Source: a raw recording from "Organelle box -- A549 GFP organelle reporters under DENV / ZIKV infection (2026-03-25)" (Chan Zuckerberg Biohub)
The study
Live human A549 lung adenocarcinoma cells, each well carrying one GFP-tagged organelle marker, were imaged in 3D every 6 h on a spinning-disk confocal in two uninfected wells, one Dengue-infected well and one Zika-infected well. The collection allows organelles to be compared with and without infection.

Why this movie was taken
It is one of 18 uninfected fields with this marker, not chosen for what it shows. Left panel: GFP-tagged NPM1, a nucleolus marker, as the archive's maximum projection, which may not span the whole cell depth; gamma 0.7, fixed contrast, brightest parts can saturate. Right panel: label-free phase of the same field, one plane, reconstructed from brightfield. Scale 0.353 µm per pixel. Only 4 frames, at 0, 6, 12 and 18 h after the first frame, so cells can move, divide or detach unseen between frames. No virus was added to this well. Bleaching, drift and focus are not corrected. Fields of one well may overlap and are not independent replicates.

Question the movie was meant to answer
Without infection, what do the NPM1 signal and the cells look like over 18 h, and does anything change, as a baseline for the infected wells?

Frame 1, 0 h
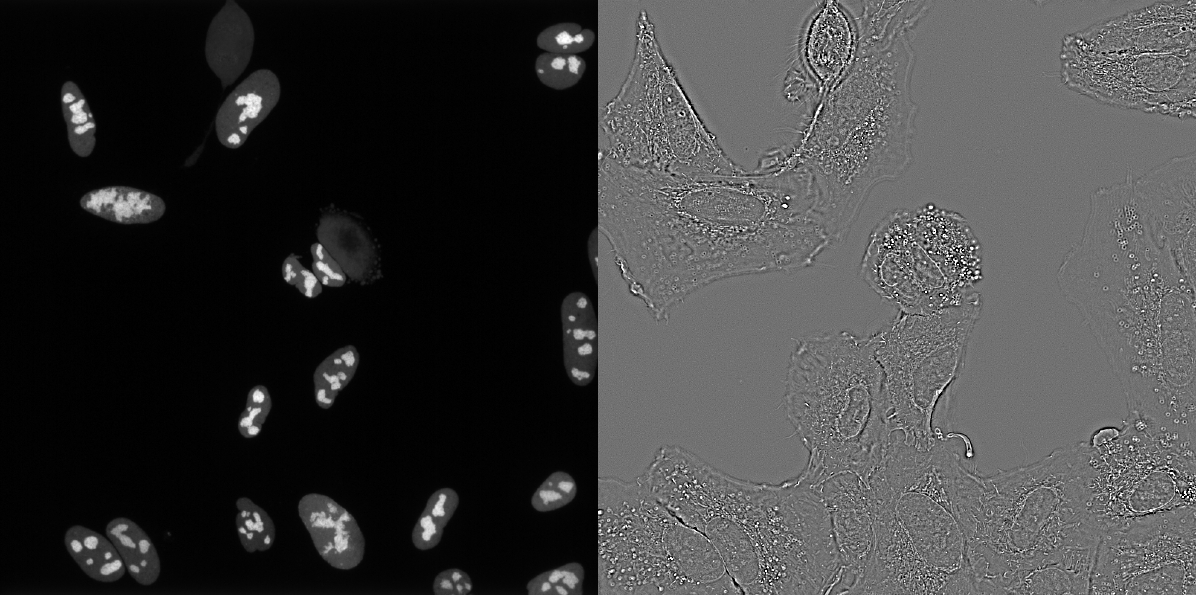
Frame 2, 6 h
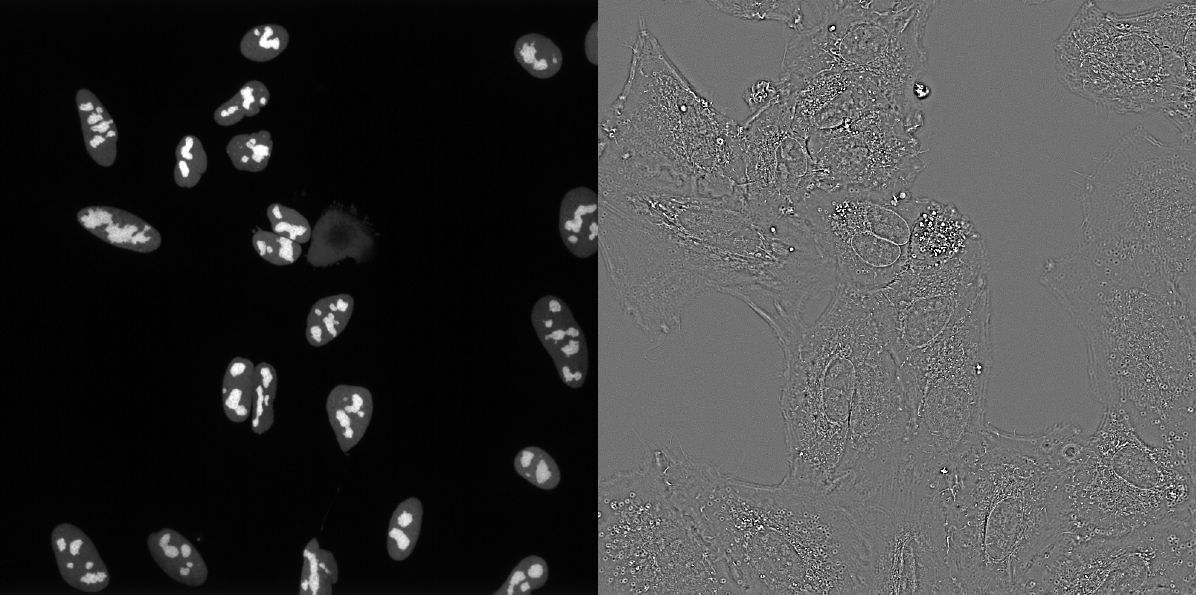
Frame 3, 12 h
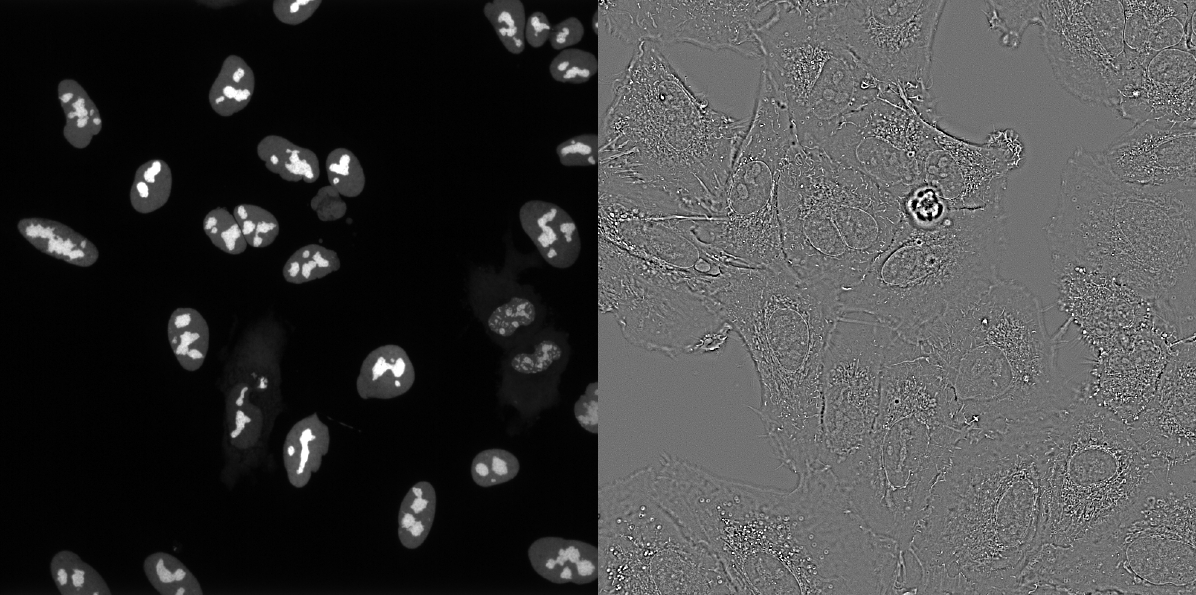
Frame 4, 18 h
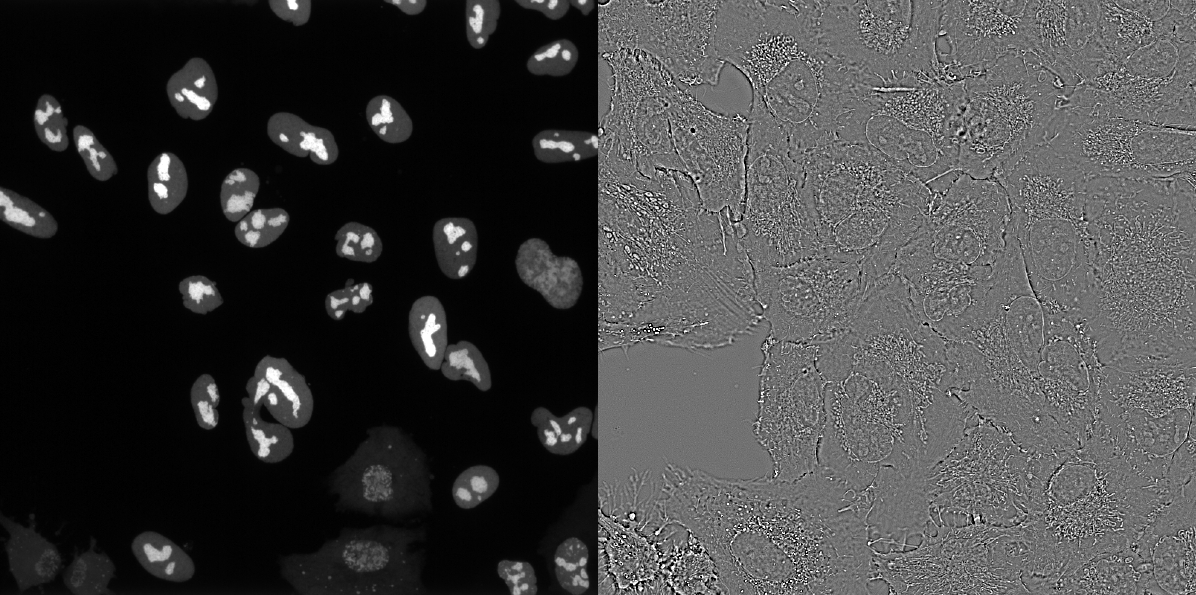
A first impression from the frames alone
Nucleoplasmic NPM1 appears to leak while nucleoli persist, and may later recover. Seen: at 12 h one nucleus keeps bright nucleoli, but its nucleoplasmic signal is weak and its cytoplasm is faintly labelled. At 18 h a nearby lobed nucleus has normal nucleoplasm and unlabelled cytoplasm. Established: the mobile nucleoplasmic pool can escape through an envelope rupture, and ruptures can be resealed. Inference: the condensed nucleolar pool may outlast a rupture and help refill the nucleoplasm. This differs from mitosis, where nucleoli also disperse. Identity across the 6 h gap is inferred.

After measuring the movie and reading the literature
One nucleus leaks NPM1, then possibly recovers
In one uninfected cell, a nucleolar protein has spilled from the nucleus into the rest of the cell while the nucleoli stay bright, and six hours later what may be the same nucleus looks normal again, as expected if the nuclear envelope tore and healed.

No envelope or import marker was imaged and frames are 6 h apart, so rupture and recovery are inferences about one cell (1 clear case in 6 movies).

What is seen: at 12 h a narrow, indented nucleus in an uninfected A549 cell has dim nucleoplasm (67), labelled cytoplasm (18; 0.8 in a neighbour) and bright, unsaturated nucleoli (574). None of 77 intact nuclei in this movie, and 1 of 269 in four uninfected fields, is nearly as dim. The haze fills the outline of this cell. One nucleolar body has only cytoplasm-level signal around it, suggesting a drained lobe or extruded material. Maximum projection could alter the absolute nucleus-to-cytoplasm ratio or hide a thin lobe, but would not single out one cell among normal neighbours.

Division is the main rival. Cells just after division also have labelled cytoplasm, and their nuclear/cytoplasmic ratios (2.7-20) include this cell's 3.9, so that ratio does not help. Absolute level does: 12 of 12 nuclei in six probable post-mitotic pairs are brighter (108-169 against 70 by the same measure). This cell also has no labelled sister, is flat and has large nucleoli. Barrier loss in interphase is best supported, about 75%.

Recovery is weaker, about 65%. The 'deeply lobed' nucleus at 18 h is better read as two overlapping nuclei. The lower one resembles the leaky nucleus in shape, and its nucleoplasm (102) and nucleoli (676) match a 6 h candidate (105 and 681). Those values hold for four ways of splitting the overlap, and only 1 of 255 pairings of isolated nuclei agreed comparably. But the match was chosen after looking, and total signal at 18 h ranges from 335k to 596k with the split, so conservation of total NPM1 cannot be claimed.

The first reader's idea that nucleoli refill the nucleoplasm is not supported: nucleolar signal was about 25% lower during the leak than in the 6 h candidate at all cut-offs, and its later course is not measurable. Re-import of the cytoplasmic pool would be a simpler source (inference).

Of five other movies, none has a second clear case and three have ambiguous ones. No infection effect was tested.

The record has no paper. The nearest paper opened, PMC8657813, follows leak and refill of an NLS reporter after interphase rupture; rupture linked to curvature has been studied using A549 cells. What is left as new is the NPM1 partition in one cell. Only passages were read. The practical point is a caution: cytoplasmic NPM1 in a single cell also occurs without infection.

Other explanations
1. Late early-G1 cell with incomplete import: about 10%. For: cytoplasm (18) and ratio (3.9) lie inside or at the edge of the post-mitotic range (cytoplasm 8-41, ratio 2.7-20), and one uninfected pair (other4 frame 4) has fairly large nucleoli with unequal cytoplasm, 8 and 20. Against: 12 of 12 post-mitotic nuclei have brighter nucleoplasm, and no sister is seen.
2. Mitotic entry with nucleoli not yet dissolved: about 9%. For: NPM1 is diffuse in mitosis, and other2 frame 2 may show this stage. Against: flat cell, broad nucleoli, nucleoplasm still above cytoplasm, and one probable undivided nucleus later.
3. Stress, transport block or dying cell: about 5%. Against: likely recovery and no shrinkage; the abstract of PMC5133708 reports NPM1 moving into the nucleoplasm in nucleolar stress, opposite to this.
4. Overlapping cell, or projection, focus or display artefact: about 1%. Other nuclei in the same frame are normal.
5. For recovery only: a different nucleus at 18 h, about 35%.

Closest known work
Nearest: PMC8657813 (opened, passages): HT1080 cells with mCherry-NLS; cytoplasmic accumulation marks interphase rupture and return of the ratio marks repair. Same: leak and refill in a human cancer line. Differs: NLS reporter, time-lapse; nucleoli not mentioned in the passages read. Left as new: only the split of NPM1 between nucleolus and nucleoplasm, in one cell.
PMC8928808 (opened, passages): A549 and other cells; high curvature dilutes lamin-B and favours rupture, and rupture mislocalises nuclear proteins. Differs: passages read did not mention nucleoli or NPM1.
PMC8750110 (opened, passages): review; transient rupture lasts minutes up to an hour, repaired by ESCRT-III.
PMC9512039 (opened, passages): review; repair in minutes to a few hours, most cells recover.
PMC11123513 (opened, passages): review; spontaneous rupture with weakened lamina or high curvature.
PMC12715200 (opened): envelope-repair proteomics; no match for the nucleolus or NPM1.
PMC11405525 (opened, passages): loss of a nucleolar protein destabilises the nuclear membrane and leaks DNA; a different question.
PMC5133708 (not opened, abstract): NPM1 goes to the nucleoplasm in nucleolar stress.
Vargas et al. 2012 and De Vos et al. 2011, cited as original reports, were not read (PMC3342953 unavailable).

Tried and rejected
Single deeply lobed nucleus at 18 h: replaced by two overlapping nuclei. Nucleolar pool as source of refilling: not supported. Conservation of total signal as proof of identity: withdrawn, because the hand split changes the 18 h total from 335k to 596k. Nuclear/cytoplasmic ratio as a test against early G1: fails, the ranges overlap; only the absolute nucleoplasm level separates them. Overlapping-cell source: rejected. Other4 frame 4 pair: not counted as a repeat, looks post-mitotic. Positive control: the ring measure does find cytoplasm in known post-mitotic cells. Infection link: not tested.

